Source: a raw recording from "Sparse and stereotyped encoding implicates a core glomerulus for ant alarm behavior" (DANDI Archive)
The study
The authors image odour-evoked calcium signals in the antennal lobe, the brain's first smell centre, of living clonal raider ants (Ooceraea biroi). They ask how alarm pheromones are represented across its glomeruli and how alike this is between individuals.

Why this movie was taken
It is one of many trials, in several ants, with alarm pheromones, general odorants or paraffin oil control; it was not chosen for what it shows. Here a worker 97-104 days into adulthood received the alarm pheromone 4-methyl-3-hexanol (48%) from 2.3 to 7.3 s. GCaMP6s in olfactory sensory neuron axons brightens as calcium rises. Right antennal lobe; up is lateral, right is anterior (the picture may be rotated or mirrored). Two-photon maximum projection of 8 of 33 planes, 35-140 µm deep, 15 µm apart, so depth is lost; 40 volumes, about 1.2 s apart, 0-47.18 s; 0.385 µm per pixel. Left: fluorescence, dim planes brightened up to 5-fold. Right: largest dF/F among planes against the first two volumes, black (0% or less) to white (+155%); falls are not shown. Sideways movement was corrected per plane, but bleaching was not; movement or depth drift can cause speckle, patches or bright edges at right.

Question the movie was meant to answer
Does fluorescence in the antennal lobe change around the odour stimulus and, if so, where, when and for how long?

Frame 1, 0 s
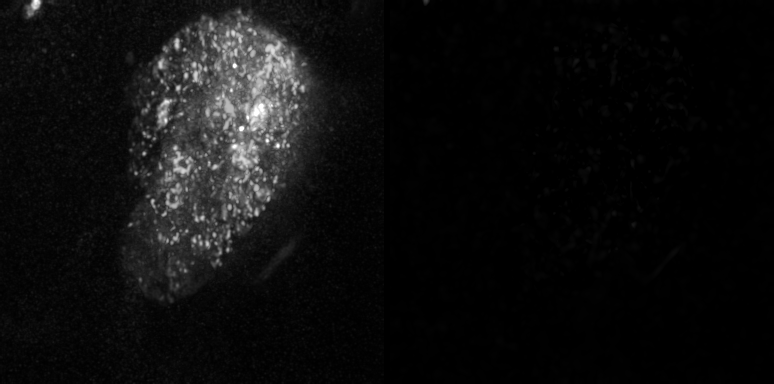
The antennal lobe of this ant is at rest, before any odour arrives. Olfactory sensory neurons in the antenna send axons here, and in insects generally, axons from neurons sharing a receptor converge on one glomerulus, where they synapse onto projection neurons and local interneurons. Clonal raider ants have roughly 500 glomeruli, so an odour can be encoded by which of them become active. When odour opens receptor channels, spikes reach the axon terminals and calcium enters through voltage-gated channels. GCaMP6s in those terminals reports this input, not the output of projection neurons. The trial asks which terminals 4-methyl-3-hexanol, a volatile alarm pheromone, recruits from 2.3 s, and for how long.

Sensory axons fill an oval neuropil with resting GCaMP6s fluorescence, dimmer in a lobe at the medial-posterior end. Dense bright puncta stud it; these are probably reporter-rich axon swellings or aggregates, perhaps with some autofluorescent granules in this older worker, so their brightness alone does not mean activity. Individual glomeruli are hard to separate because several depths are superimposed. The dF/F map is almost black, with only faint specks, but this volume is half of its own baseline, so that darkness rules out neither steady spontaneous firing nor elevated resting calcium.

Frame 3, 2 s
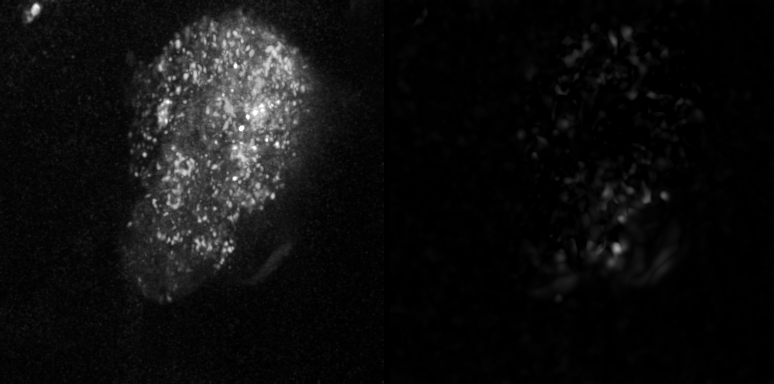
The antennal lobe is being deformed as the odour valve opens, and this volume, at about 2.4 s, does not yet show a clear sensory response. The anterior-medial border of the neuropil, straight at rest, now has a notch, the puncta beside it have shifted by about half a micrometre, and the faint strip of tissue outside the lobe has bent. The dF/F map brightens as scattered specks and small crescents, strongest along that medial border, with streaks outside the neuropil too. Calcium entering the terminals of one receptor class should instead fill a compact, glomerulus-sized patch.

Muscle contraction, gut movement or a haemolymph pulse probably pushes the brain. A weaker change at the same border at about 1 s, before the odour, suggests the movement did not need the pheromone. Another ant given only paraffin oil shows a comparable jolt as the valve opens, so a mechanical effect of the valve or a general startle is as likely as any reaction to this odour. Early calcium entry could be hidden among the brightest medial spots; persistence in place once the tissue settles would support it.

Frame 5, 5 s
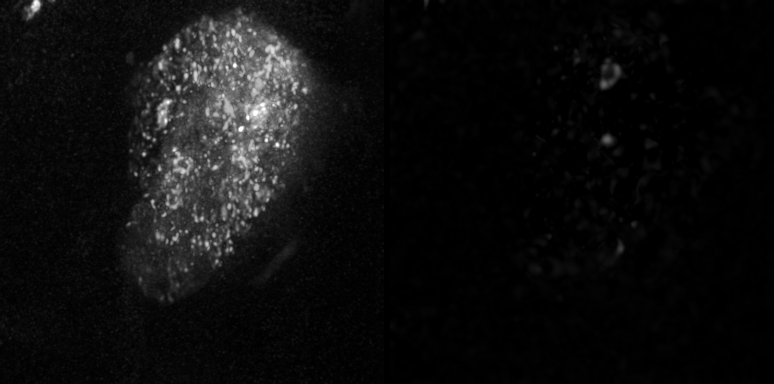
The sensory axons now give the first plausible odour response, confined to a few places, while the tissue settles. By about 3.6 s the medial border has largely relaxed and most brightening there has gone, so those earlier spots were mainly movement. At 4.8 s, about 2.5 s into the pheromone, a compact, ring-like patch of raised dF/F stands out in the lateral half of the lobe, with a smaller spot medial to it. The spot was already faintly present in the same place one volume earlier; the ring was not clear then.

Calcium is probably entering terminals of one or two receptor classes. In other social insects, sensory axons end mainly in a glomerulus's outer rind, which could explain the ring, though a bright resting core would also lower dF/F there. Odour travel and slow GCaMP6s kinetics could account for the delay. A shift in depth is still possible, and persistence would argue against it; the remaining medial crescent is probably residual movement.

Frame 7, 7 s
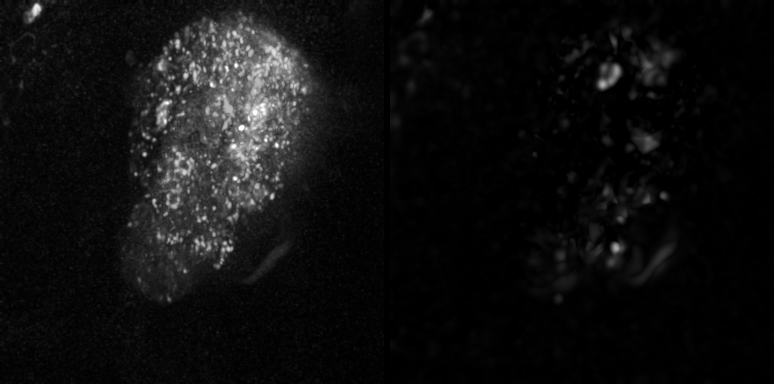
One compact group of sensory axon terminals may now be responding to the pheromone, while the tissue begins moving again. The lateral ring brightens from 4.8 to 6 s and stays strong at about 7.3 s, just as the odour ends. It keeps its place and outline while the distortion is strongest medially, which fits sustained calcium entry into one glomerulus. Its brightest part, however, coincides with a raw punctum that was hardly visible there at rest, and the same site stays silent in another trial of this ant with the same odour. A small local depth shift, or spontaneous activity, therefore remains a real alternative.

A second candidate, an angular patch in the anterior half midway across the lobe, grows over three volumes from a faint trace, perhaps a more slowly recruited input. A diffuse anterolateral patch appears only in the last volume and is less certain.

The small spot I grouped with the ring has faded, so it was probably not a sustained response. Medially, the border notch returns and the strip outside the lobe shifts and brightens too, so most scattered signal there is probably movement, though it could hide real responses.

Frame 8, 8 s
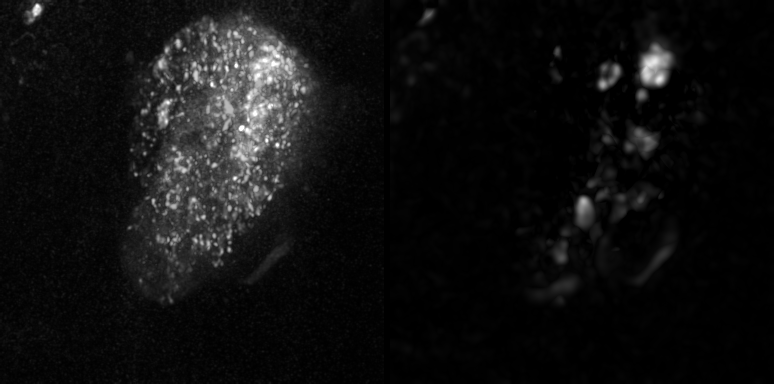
Two further groups of sensory axon terminals now appear strongly active, just after the odour valve closes. At about 8.5 s, the diffuse anterolateral patch I called uncertain has become compact, lobed and the strongest dF/F signal in the lobe. A smooth medial oval, barely visible one volume earlier, becomes the second strongest, reaching about +110%. Raw fluorescence rises at both sites. Calcium is probably entering one glomerulus, or a few neighbours superimposed in depth, at each. The anterolateral rise began by 7.3 s, so a pure response to odour offset is unlikely. Delayed odour arrival, slower receptor recruitment and GCaMP6s lag are better explanations; a later study with this type of olfactometer reports a 3 s delay in redirecting air through the odour vial (PMC11265976). Since most of both increases spans one volume while tissue is displaced, persistence is still needed.

The lateral ring keeps its place but dims somewhat, so its signal may already be falling as the others grow. The angular patch brightens further in place, strengthening the case for a slower response.

Medially, the bright border spot has vanished. The oval lies roughly 20 µm from it, much farther than the sub-micrometre shift of the medial tissue, so sideways movement does not explain the oval, though a depth shift could add to it.

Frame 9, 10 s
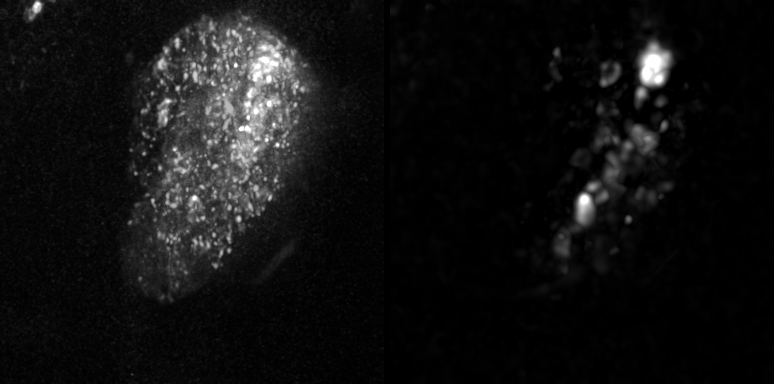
Calcium keeps rising in the strongest sensory terminals about 2.4 s after the odour valve closed, as the tissue settles. At about 9.7 s, parts of the anterolateral patch reach the +155% ceiling of the map. It holds its place and lobed outline, so a real response now looks much likelier than displacement. GCaMP6s lag alone struggles to explain a rise this late; odour probably still reaches the antenna or keeps receptors active.

The medial oval also brightens in place, and its lateral end reaches the same ceiling while the strip outside the lobe fades back, which makes movement an unlikely cause. It is probably another responding glomerulus. Two smaller spots now stand beside it, on its lateral and anterior side, perhaps neighbouring glomeruli.

Between the oval and the anterolateral patch, a band of weaker patches emerges around the persistent angular patch, and the small spot that had faded by 7.3 s brightens again within it. Less sensitive receptor classes may be joining, though residual depth shift could contribute. The lateral ring dims further, so if its signal is calcium, its terminals follow a different time course, perhaps through receptor adaptation or presynaptic inhibition.

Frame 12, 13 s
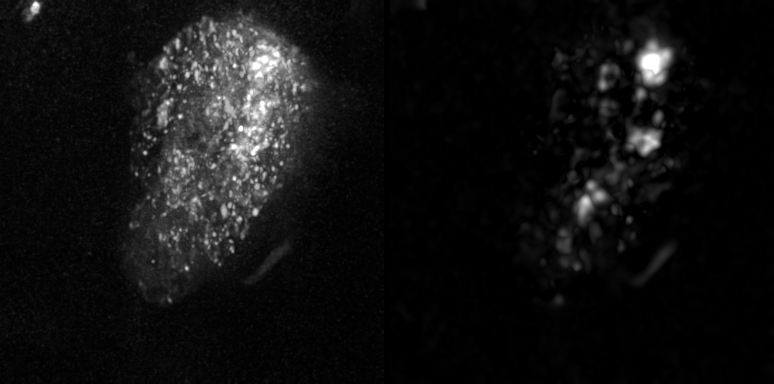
Calcium stays high in the core of the strongest sensory terminals about 6 s after the odour valve closed, but renewed tissue movement obscures how the weaker ones are changing. The anterolateral patch keeps its place, and its core remains at the map's ceiling through about 13.3 s, which hides any small rise or fall there. Lingering odour or sustained receptor firing, plus slow GCaMP6s decay, probably prolongs it. Its medial lobe starts to dim at 12.1 s and more clearly at 13.3 s, so calcium there may already be falling, although displacement could contribute. The medial oval holds nearly steady at the ceiling to 12.1 s, supporting a real response.

The strip outside the lobe brightens clearly at 12.1 s. One volume later the angular patch jumps in brightness, the oval dims and narrows, the band between them breaks up and new speckle appears. The lateral ring also brightens after its decline, with a second spot beside it. Such simultaneous opposite changes suggest a depth shift rather than a new wave of input. The angular patch could still be gaining calcium, since it was already active, but it must persist once the tissue settles.

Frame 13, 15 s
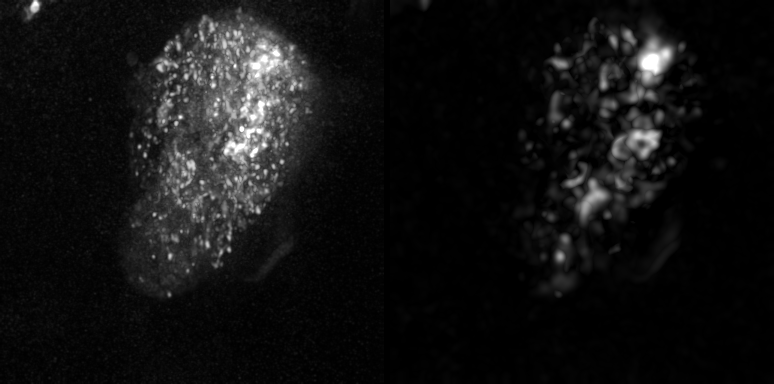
The antennal lobe is shifting more strongly at about 14.5 s, while the strongest sensory terminals still hold high calcium about 7 s after the odour valve closed. Crescents, bars and specks now appear through most of the lobe, including its posterior border, and the raw puncta look different in shape and arrangement. This is what displaced or depth-shifted puncta would produce; broad recruitment of new receptor classes would more likely fill compact patches.

The anterolateral patch stays in place with its core at the map's ceiling, so lingering odour or sustained firing remains likely. Its medial lobe dims for a third volume, which suggests that calcium is declining there, though displacement adds uncertainty.

The angular patch stays bright around a darker centre, favouring a real response, but the crescent now beside it warns that movement adds to its signal. The lateral ring breaks into an arc, and the medial oval reshapes into a broader patch, so neither gives a reliable time course here.

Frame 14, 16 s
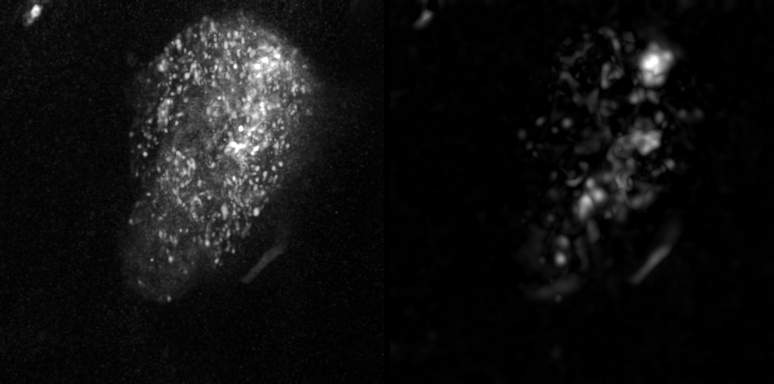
The strongest sensory terminals may be starting to lose calcium, about 8.4 s after the odour valve closed, though the tissue is still displaced. In the anterolateral patch, the core at the map's ceiling shrinks to a small remnant while the lobed outline stays in place and its medial part holds. That would fit falling receptor drive as odour clears, followed by slow GCaMP6s decay, but a depth shift could also do this.

The angular patch dims and its dark centre partly fills, while the crescent beside it fades to a faint arc. Its jump at 13.3 s was therefore probably mostly movement, although the signal that remains still favours a real response. Many crescents elsewhere fade too, too patchily for a shared decay.

The brain has moved to a new position rather than back to rest: the strip outside the lobe brightens sharply, and a band runs along the medial-posterior border. The broad medial patch resolves again into the oval and the smaller spots that stood beside it before the movement, so the merging was distortion and the separate sites are probably neighbouring glomeruli.

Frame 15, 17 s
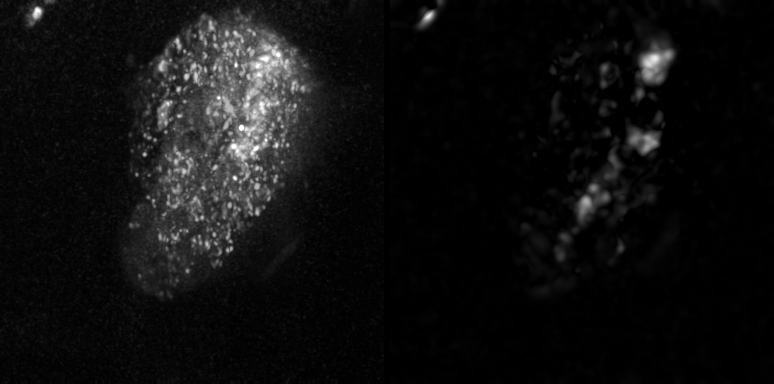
Calcium in the strongest sensory terminals is probably now falling slowly, about 9.6 s after the odour valve closed, as the tissue settles. The anterolateral patch keeps its place and lobed outline, but no part of it reaches the map's ceiling any longer. Because this continues while the distortion relaxes, waning receptor drive and slow GCaMP6s decay now explain it better than a depth shift alone.

The strip outside the lobe and the medial-posterior band fade along with most scattered crescents, so the displacement at 16 s was transient rather than a lasting new position. The relaxation is incomplete: a bright structure outside the lobe's posterolateral side strengthens.

The angular patch survives as a compact signal only slightly weaker than before, which supports lasting calcium elevation there. Medially, the oval persists while its neighbours dim, so at least one responding glomerulus remains likely. The lateral ring is only a faint outline, too weak to separate calcium from residual displacement.

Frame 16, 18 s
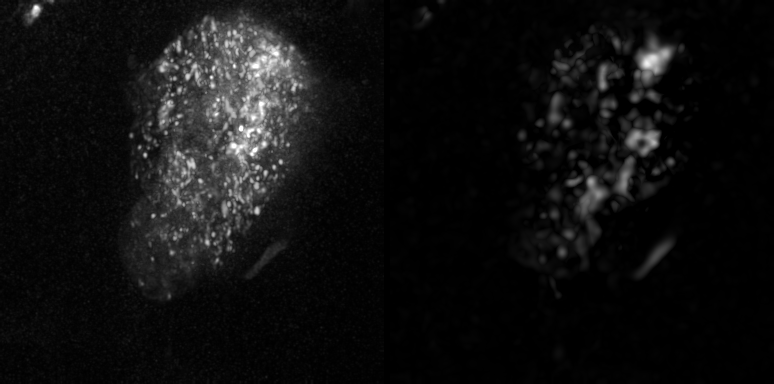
The antennal lobe is displaced again about 11 s after the odour valve closed, so this volume says little about how fast calcium is falling. The strip outside the lobe brightens strongly while the structure outside its posterolateral side fades, and speckle and short bars return across the neuropil. The tissue is probably swinging between positions, driven by muscle, gut or haemolymph, rather than new receptor classes being recruited.

The strongest sensory terminals still hold high calcium: the anterolateral patch keeps a bright core, about as bright as one volume earlier. Its medial lobe shrinks and dims, which could be local decay but is just as likely displacement.

The angular patch stays in place, supporting lasting calcium elevation there, but its dark centre reopens as the tissue moves, so that hollow is probably partly a movement effect rather than glomerular structure. The medial spots merge into a broader patch beside a new bar, leaving their number of glomeruli unresolved.

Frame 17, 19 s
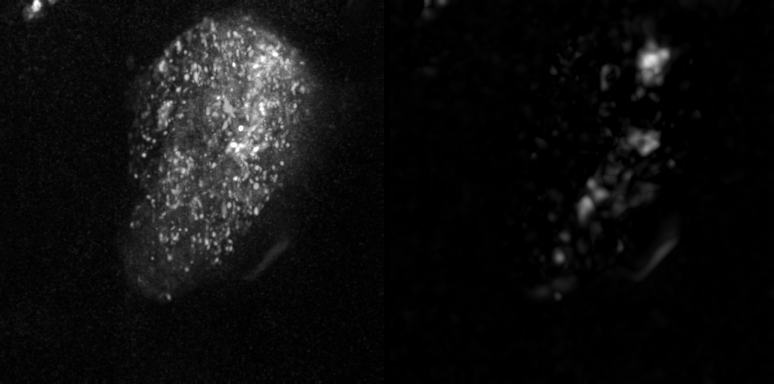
The tissue settles again about 12 s after the odour valve closed, leaving a small set of sensory terminals still holding raised calcium. Most speckle across the neuropil disappears within one volume and the strip outside the lobe dims slightly, so that scattered signal was mainly displacement.

The anterolateral patch keeps its place and bright core, now a little dimmer. Its medial lobe regains its outline but not its brightness, so the fragmented shape at 18 s was movement while the dimming there was probably real decay. The decay is slow, probably reflecting residual receptor drive as well as GCaMP6s kinetics.

The angular patch dims and its hollow partly fills again, as it did when the tissue settled before. Medially, the bar vanishes and the broad patch resolves again into separate spots, the more posterior being the largest. Their return favours real input, perhaps to neighbouring glomeruli. Laterally, the arc fades to a faint ring outline, so some calcium may linger there, though residual depth shift could produce it.

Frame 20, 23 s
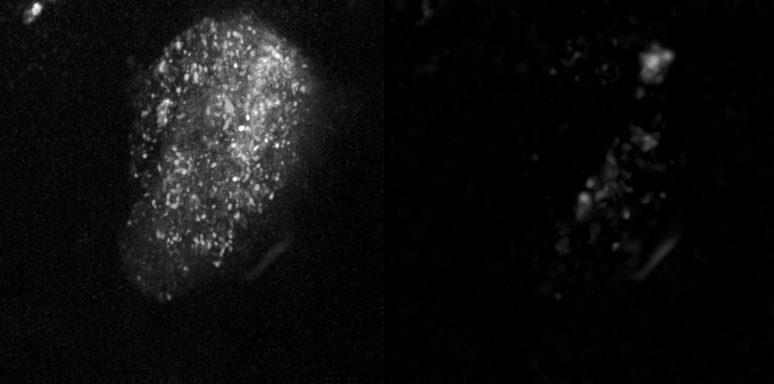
Calcium is now falling more clearly in the responding sensory terminals, about 16 s after the odour valve closed. The anterolateral patch dims step by step over three volumes, through one disturbed volume and back into a quieter one, while keeping its lobed outline. Its core now sits well below the map's ceiling. This makes real decay likelier than displacement, probably because receptor drive is waning as odour clears; uncorrected bleaching may add a little.

The angular patch falls faster. It brightens at 20.6 s with its hollow reopening, as in earlier disturbances, then fades over two volumes to a faint remnant. Its terminals may be losing calcium sooner, though a depth shift could exaggerate the drop. The more posterior medial spot persists, dimmer, while its neighbour fades further.

The lateral ring brightens along with surrounding speckle at 20.6 s, then nearly vanishes by 23 s, so the lingering calcium I suggested there was probably mostly movement.

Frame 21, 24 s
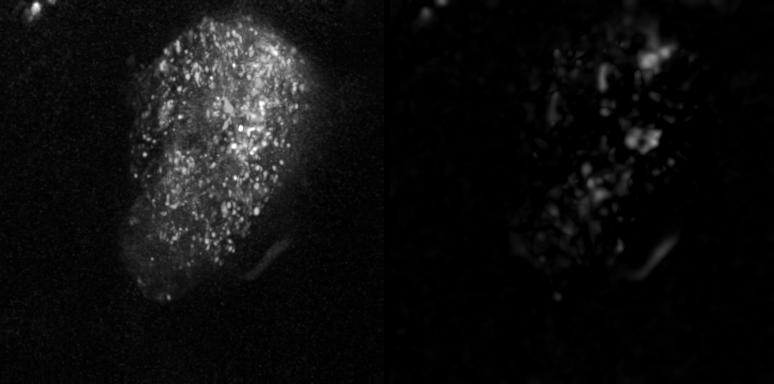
The antennal lobe is displaced again about 17 s after the odour valve closed, so the apparent calcium changes here are mostly unreliable. Specks and crescents return through the neuropil in one volume, and the structure outside its posterolateral side brightens too, which points to tissue movement rather than new odour input.

The angular patch rebounds in the same place as a bright rim around a reopened dark centre, as in earlier disturbances. A new burst of receptor firing this late is unlikely, so my reading that its terminals lose calcium faster now looks unsafe: the depth shift probably exaggerated that fall as well as this rise.

The anterolateral patch loses most of its medial lobe, but its core dims only slightly, consistent with slow decay there. The more posterior medial spot nearly vanishes while its neighbour persists and a faint patch beside them strengthens; such opposite changes probably reflect displacement. The lateral ring reappears only as an arc, too briefly to count as calcium.

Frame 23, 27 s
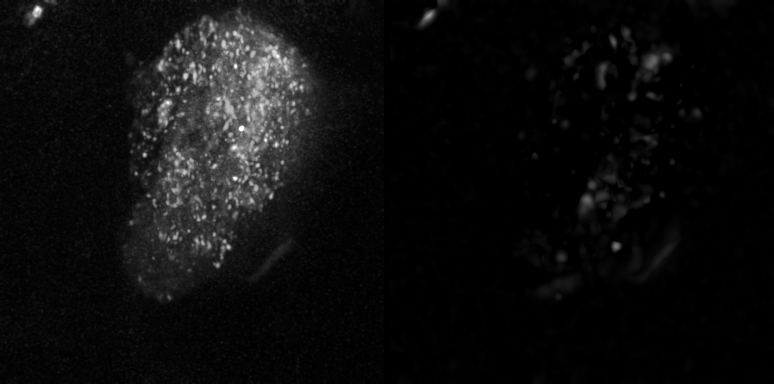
Calcium keeps draining from the main responding sensory terminals about 19 s after the odour valve closed, although the tissue is still moving. The anterolateral patch dims through both volumes, most by 26.6 s, while its two-part core stays in place. Falling receptor drive and slow GCaMP6s clearance are the likeliest causes, with a small contribution possible from bleaching.

The angular patch breaks up at 25.4 s amid fresh speckle, then fades to fragments about half as bright as its remnant in the quieter volume at 23 s. Most of its calcium has therefore probably gone, and I was too doubtful of that decline at 24 s. The more posterior medial spot returns over two volumes, so its loss was mostly displacement and some calcium may remain there.

The lateral arc persists, contrary to my calling it brief, but a sustained depth shift could explain it. A new compact spot and band near the medial border are probably movement, since the structure outside the posterolateral side also brightens.

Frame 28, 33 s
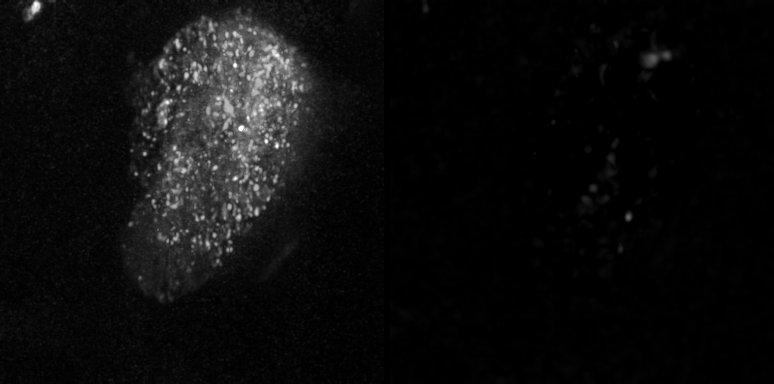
The antennal lobe returns close to its resting position about 25 s after the odour valve closed, showing that the anterolateral terminals hold the clearest remaining calcium elevation. Movement first spreads speckle through the neuropil, peaking near 30 s, and the strip outside the lobe brightens through 31.5 s. By 32.7 s nearly all of this vanishes, along with most of the signal outside the posterolateral side.

The anterolateral patch stays in place throughout, far below its peak. Its core rebounds at 27.8 s, so part of the drop I saw at 26.6 s was movement, then dims in every volume and by 32.7 s has lost about a third of that signal. Calcium is therefore still falling steadily, at much the same fractional rate as before. Sensor kinetics alone would hardly last this long; residual odour or slow calcium extrusion is likelier.

The angular patch is absent, supporting its decay. The lateral arc is almost gone, so it was mostly depth shift. Only faint spots remain medially, so calcium there is nearly back to baseline; the small bright spot near the border is not where the earlier one was and is probably movement.

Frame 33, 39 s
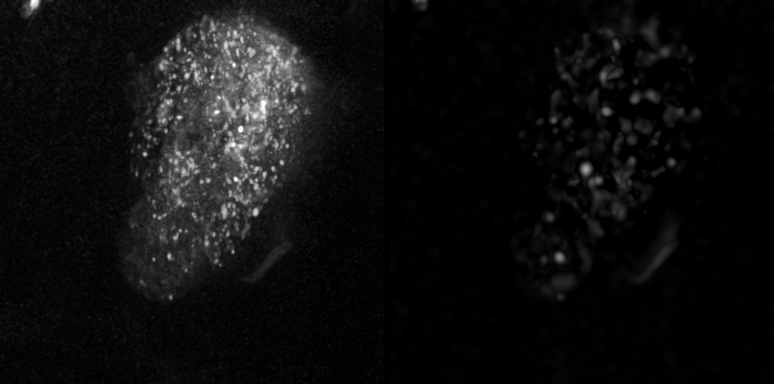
Calcium in the anterolateral terminals is approaching baseline about 30 s after the odour valve closed. At 37.5 s the antennal lobe briefly returns to the near-resting position it held at 32.7 s, so the two volumes can be compared. Between them the anterolateral patch loses roughly another 40% or more of its signal and becomes a faint remnant, and the medial spots weaken further. This is probably the tail of the response, continuing the steady decline seen before, as receptor drive ends and the terminals clear their calcium, with bleaching perhaps adding a little.

On either side of this pause the tissue moves. A curved medial bar appears at 36.3 s as the strip outside the lobe brightens, then vanishes within one volume, too briefly for a credible GCaMP6s response. At 38.7 s speckle spreads through the whole neuropil, even its dim medial-posterior lobe, and the strip brightens again. Muscle, gut or haemolymph movement explains this better than renewed sensory input.

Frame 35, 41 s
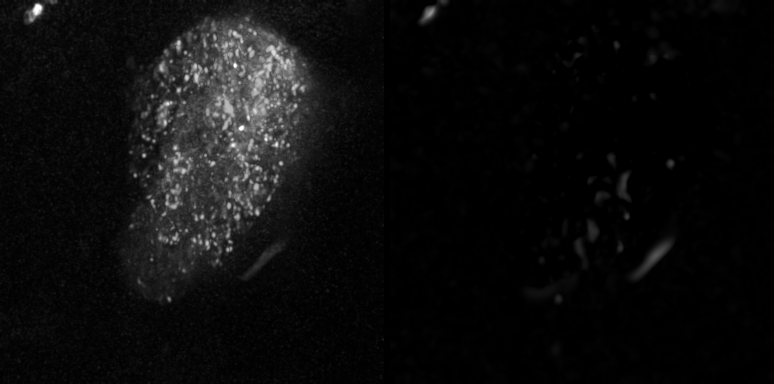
The antennal lobe's sensory axons show no renewed odour response about 34 s after the valve closed; the tissue is recovering unevenly from its latest displacement. Over two volumes the speckle that filled the neuropil at 38.7 s first thins, then almost disappears from the lateral half, including where the lateral ring and angular patch had been. Its rapid loss across so many unrelated places supports movement rather than a late wave of receptor firing.

With the lateral half quieter, only faint traces remain near the anterolateral patch, so calcium in those terminals is probably at or near baseline. Bleaching could hide a small residual elevation.

The medial side has not returned to rest. Crescents and short bars remain there, a faint band lies along the medial-posterior border, and the strip outside the lobe brightens, as does the structure beyond its posterolateral side. Muscle, gut or haemolymph forces are probably still deforming the brain, so the medial signals cannot be read as lingering pheromone input.

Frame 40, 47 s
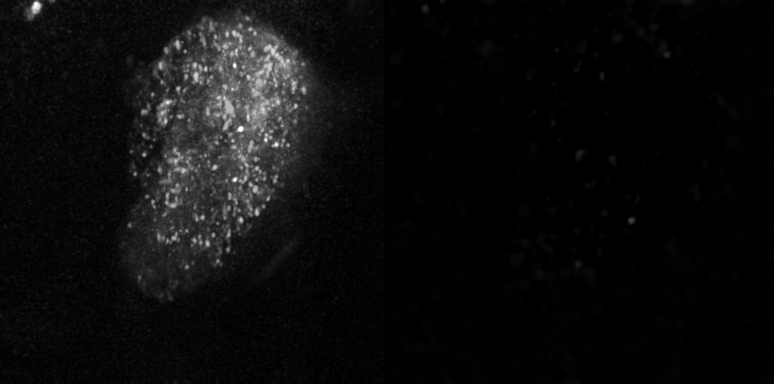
The sensory terminals end the trial with calcium at or near baseline, about 40 s after the odour valve closed. The lobe returns close to its resting position at about 42 and 47 s, and in both volumes only faint traces remain at the anterolateral patch, with no clear signal at the ring, angular patch or medial oval. Bleaching, or a fall below baseline that this map cannot show, could hide small residual changes.

Between these pauses the brain is displaced again, mainly medially. The crescents seen at 41 s vanish by 42 s, then several reappear in the same places at about 45 s as the strip outside the lobe brightens. This supports tissue swinging repeatedly between similar positions, probably driven by muscle, gut or haemolymph, rather than spontaneous terminal activity.

Overall, the anterolateral terminals gave the clearest response, outlasting the odour by tens of seconds, while the others were weaker or briefer. Without this ant's oil-control trial, pheromone specificity remains unproven.

